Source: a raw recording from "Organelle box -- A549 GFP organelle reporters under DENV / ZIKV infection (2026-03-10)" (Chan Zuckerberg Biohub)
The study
Live A549 human lung adenocarcinoma cells, each well carrying one of five GFP-tagged organelle markers, were imaged in 3D every 6 hours on a spinning-disk confocal. Wells were infected with Dengue virus or Zika virus, or left uninfected (two replicate wells).

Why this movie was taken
It is one field of an uninfected control well (A4), part of a collection made to compare organelle markers with and without infection. It was not chosen for what it shows and may be uneventful. Left: GFP-tagged SLC3A2, a plasma membrane marker, as a maximum projection that may not span the cells' whole depth, shown with gamma 0.7; the brightest parts can saturate. Right: label-free phase, one plane, reconstructed from brightfield. No channel reports infection. 0.353 µm per pixel. There are only 4 frames, at 0, 6, 12 and 18 h after the first frame, so cells can move, divide or detach unseen between frames. Bleaching, drift and focus are not corrected. Contrast is fixed across the movies of this marker. Fields of one well may overlap and are not independent replicates.

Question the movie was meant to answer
Without virus, do the number, shape and arrangement of the cells and the level and distribution of the SLC3A2 signal change over 18 h, and if so how?

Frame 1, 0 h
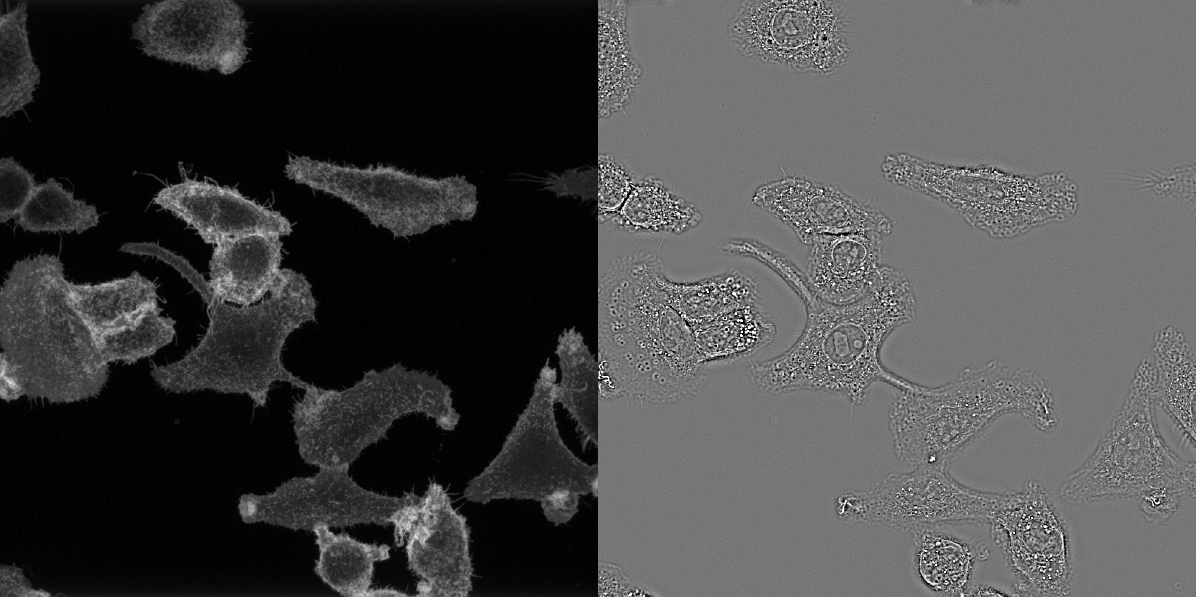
These A549 cells, an epithelial line from a lung adenocarcinoma, are spread sparsely over about 31% of the field, with room to migrate and divide. Their GFP tag sits on SLC3A2 (CD98 heavy chain), a single-pass glycoprotein that in other work escorts light chains such as LAT1 to the plasma membrane for amino-acid exchange and also binds β1 integrin, linking nutrient uptake to adhesion [PMC10562705]. With no virus in this well, the movie probes how growth and movement alone reshape the cells and their surface marker over 18 h.

At the start SLC3A2 is mostly at the surface: it outlines each cell, fills fine edge protrusions and marks short ridges and dots across the cell tops, probably microvilli and small folds. Where membrane is ruffled, runs edge-on or is shared between touching cells, more of it falls within one optical plane, so the stronger signal there need not mean denser protein. The compact central cells are about twice as bright per area as the flat tailed and triangular cells, through shape, expression or both.

The cells are attached and varied in shape: broad, triangular or elongated, several with polarized ends. Two small cells beside the broad left-hand cell already meet along a ragged SLC3A2-rich contact. One central cell has a long curved tail and a thin bridge to its neighbour, suggesting retraction after movement or incomplete separation after division. Phase shows intact nuclei with nucleoli in several cells, and no clear mitotic figure.

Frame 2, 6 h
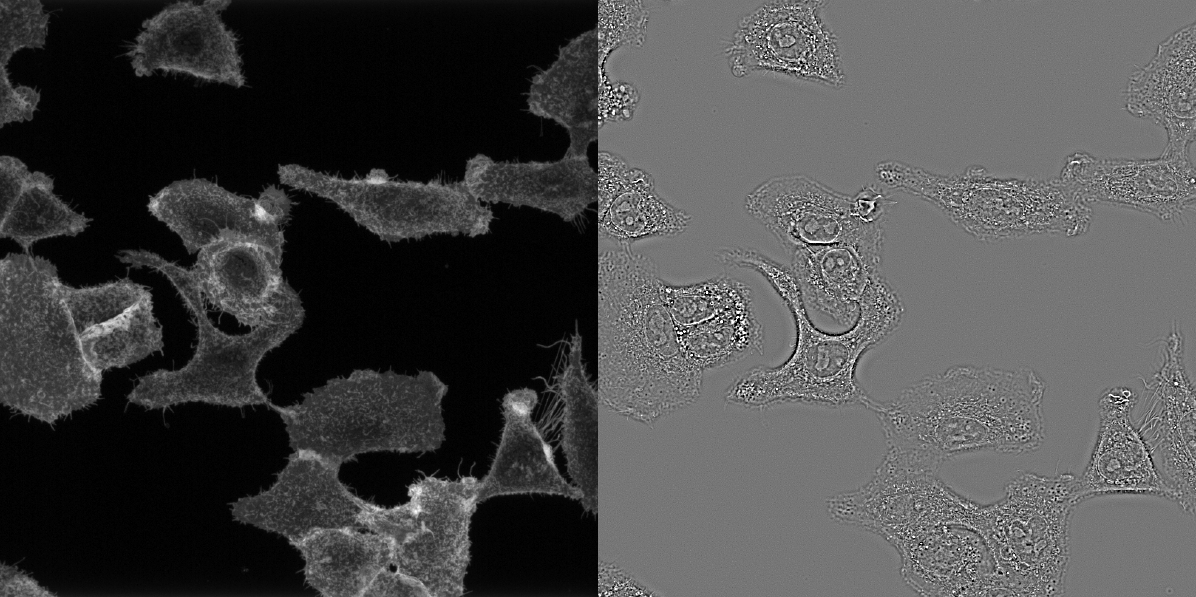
Over these six hours the cells have mainly spread, migrated and remade contacts, covering about 38% of the field instead of 31%, with SLC3A2 staying on their surfaces at nearly the same mean level per covered area. The small compact cell in the lower cluster has flattened against its neighbours, and the bridged cell has broadened from a bean into a rectangle, probably by actin-driven protrusion. The uppermost cell of the central cluster has lost about a third of its signal per area across its main body as its ruffled margin smooths, while a new ruffle gathers at one end, favouring membrane folding and shape over expression as the cause of its earlier brightness.

Cells from beyond the upper right now reach the elongated cell. The triangular cell has narrowed, brightened and separated at its tip from its neighbour, which is fringed by long, roughly parallel SLC3A2-bearing fibres, probably retraction fibres left on the substrate, though some may be filopodia. The two paired cells beside the broad left-hand cell have drawn their ragged contact into a straight, brighter seam, consistent with two apposed or folded membranes.

The curved tail persists and has broadened at its base, so retraction now looks less likely; the thin bridge also remains. No mitotic figure is visible.

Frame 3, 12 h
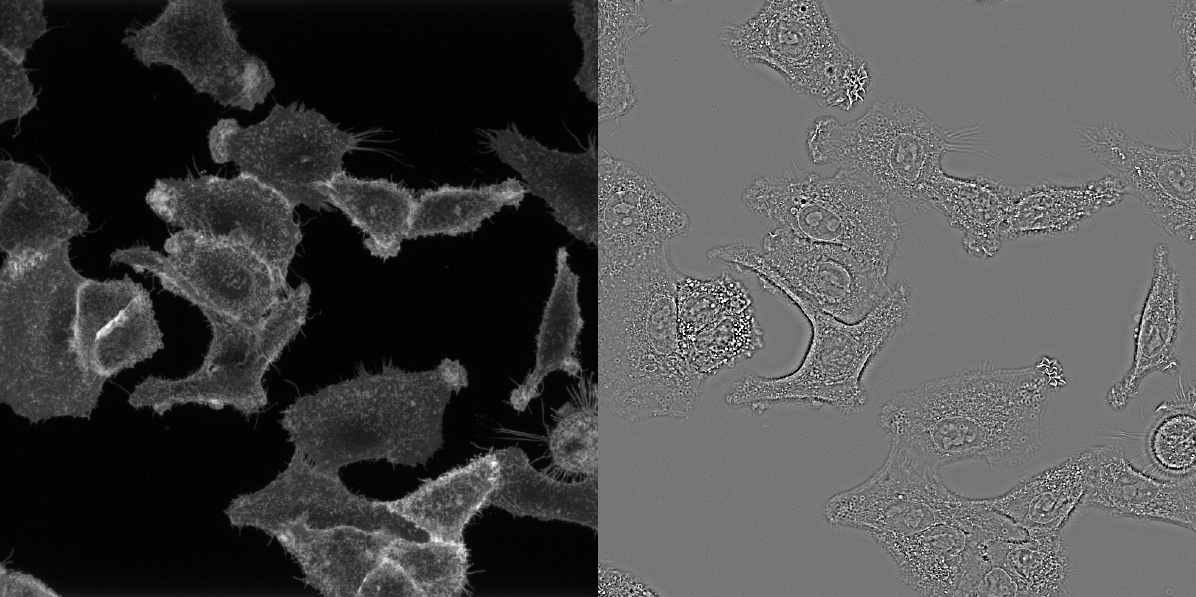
Division has probably joined migration and spreading as a source of change. At the right edge a cell is now round, with a sharp phase border and SLC3A2-bearing fibres radiating from it, close to where the fibre-fringed neighbour was. This fits mitotic rounding, in which such fibres keep the cell anchored, although no chromosomes are resolved and early detachment, which can also leave fibres in other cells [PMC10165398], remains possible. The triangular cell can no longer be identified; a flat cell and a narrow spindle-shaped cell now lie nearby. In the lower cluster the large bright right-hand cell has given way to two equally bright nucleated cells divided by a seam, probably its daughters.

Two small cells joined by an SLC3A2-rich seam now lie where the elongated cell was, and a broad, dimmer cell sits beside them. The pair together match the elongated cell in area and nearly in total signal, so they are probably its daughters. The broad cell's trailing fibres run back along the upper flank of that site, so it may be one of the earlier arrivals that crawled past, though six-hour gaps leave this open.

The ring-like central cell has spread over the base of the tail, closing the gap to the tailed cell and losing much of its concentrated SLC3A2 rim, again favouring geometry over expression. The bridge has parted, leaving only fine separate fibres in the gap, but the tail and the paired cells' seam persist. Ruffled knobs on the broad, rectangular and top-edge cells suggest local actin-driven protrusion.

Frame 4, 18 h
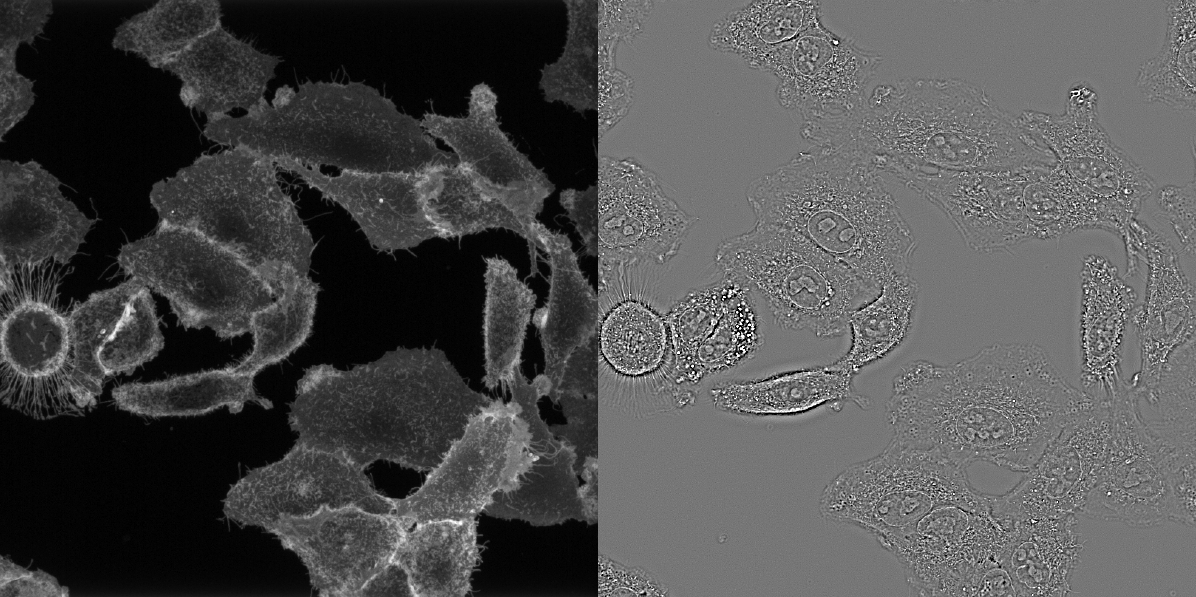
Division now probably adds cells while spreading and arrivals fill more of the substrate, about 55% of the field. The broad left-hand cell has pulled in to a sphere some 26 µm wide, leaving radial SLC3A2-bearing fibres whose lower tips still lie within about 2 µm of its former margin. Fibre tips stay put in this way in mitotic HeLa cells but slip in enzyme-detached ones [PMC10165398], so mitotic rounding is favoured, though no chromosomes are resolved. SLC3A2 is strongest in the sphere's steep rim, while its middle is no brighter than the spread cell was. The tailed cell is replaced by two narrow, phase-sharp cells joined by a slender neck, each with a nucleus, probably daughters, so its tail was not a failed division. The top-edge cell has become two nucleated cells sharing a seam, by division or a neighbour's arrival.

The round cell at the right edge is gone. Of two elongated cells near its site, one may be the earlier spindle-shaped cell; six-hour gaps leave the round cell's fate open.

The small pair has partly flattened: its clearer member has dimmed by about a quarter while ruffled membrane brightens at their contact, consistent with respreading after division. The rectangular cell has moved its ruffle to the opposite side, suggesting repolarization. The bright lower-cluster cell has spread and stayed bright, so spread shape alone does not set a cell's level. SLC3A2 remains mostly at the surface without virus, and its distribution follows spreading, rounding and contact.

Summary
A549 cells spread, migrate and probably divide on open substrate, and SLC3A2, an amino-acid transporter subunit and integrin partner in other work [PMC10562705], stays mainly on their surface throughout. From 0 to 6 h compact cells flatten, the bridged cell widens, and cells arriving from outside make new contacts, probably through actin-driven protrusion and adhesion turnover. At 12 h a round cell with radial fibres, a small seam-joined pair in the elongated cell's place and two bright cells where one large lower cell lay suggest that division has begun to contribute. By 18 h the broad left-hand cell has rounded up, two neck-joined cells, probably daughters, replace the tailed cell, and the earlier small pair has partly flattened. Within several cells the marker follows geometry, stronger where membrane is ruffled, apposed or edge-on around a rounded cell, and weaker where it spreads. This favours redistribution over changed expression for those shifts. Cells of the lower cluster, however, stay more than twice as bright as the flat rectangular cell even after spreading, so levels probably also differ between cells. Chromosomes and the divisions themselves were not seen, so lineages remain provisional.

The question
The movie answers partly. Without virus, cell shape and arrangement clearly change: compare 0 with 6 h for spreading and new contacts, and 12 with 18 h for rounding and rearrangement. Covered area rises steadily, about 31, 38, 44 and 55% of the field, and discernible nucleated or rounded cells rise from about 16 to about 24 by eye, but movement across the field edges prevents separating division from arrival. SLC3A2 stays predominantly at the surface in every frame, while its local pattern shifts among ruffles, seams and fibres. Its mean projected level per covered area stays within about 5%, so the field's total signal grows about 1.8-fold almost entirely because cells cover more ground. Bleaching is uncorrected and the projection may miss part of each cell, so a small offsetting change cannot be excluded. Three other uninfected fields, one from this well and two from the replicate well, also gain coverage with little change in mean level (within about 15%). These few fields do not establish the full range of normal behaviour for comparison with infection.

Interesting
1. The paired cells beside the broad left-hand cell already share an SLC3A2-rich contact at 0 h, draw it into a straight seam by 6 h and keep it, staying compact, to 18 h. It could be a stable, folded junction or local transporter enrichment. The persistence is clear, the cause uncertain. A second membrane dye, E-cadherin staining and z-sections would separate extra membrane from enrichment.

2. The probable daughters at 18 h lie along opposite arms of the tailed cell's earlier footprint. Retraction fibres and leftover adhesions may guide division and respreading, as known in other cells [PMC7614879]. My confidence is low to moderate. Labelled chromatin imaged every few minutes, with cells on micropatterns, would test it.

3. Ruffled, phase-dense knobs cap some cell ends in every frame, and the rectangular cell's lies at opposite ends at 12 and 18 h. They could be leading ruffles, macropinocytic sites or retracting tails. The structures are clear, their function is a guess. Fast actin imaging with fluorescent dextran uptake would distinguish these.

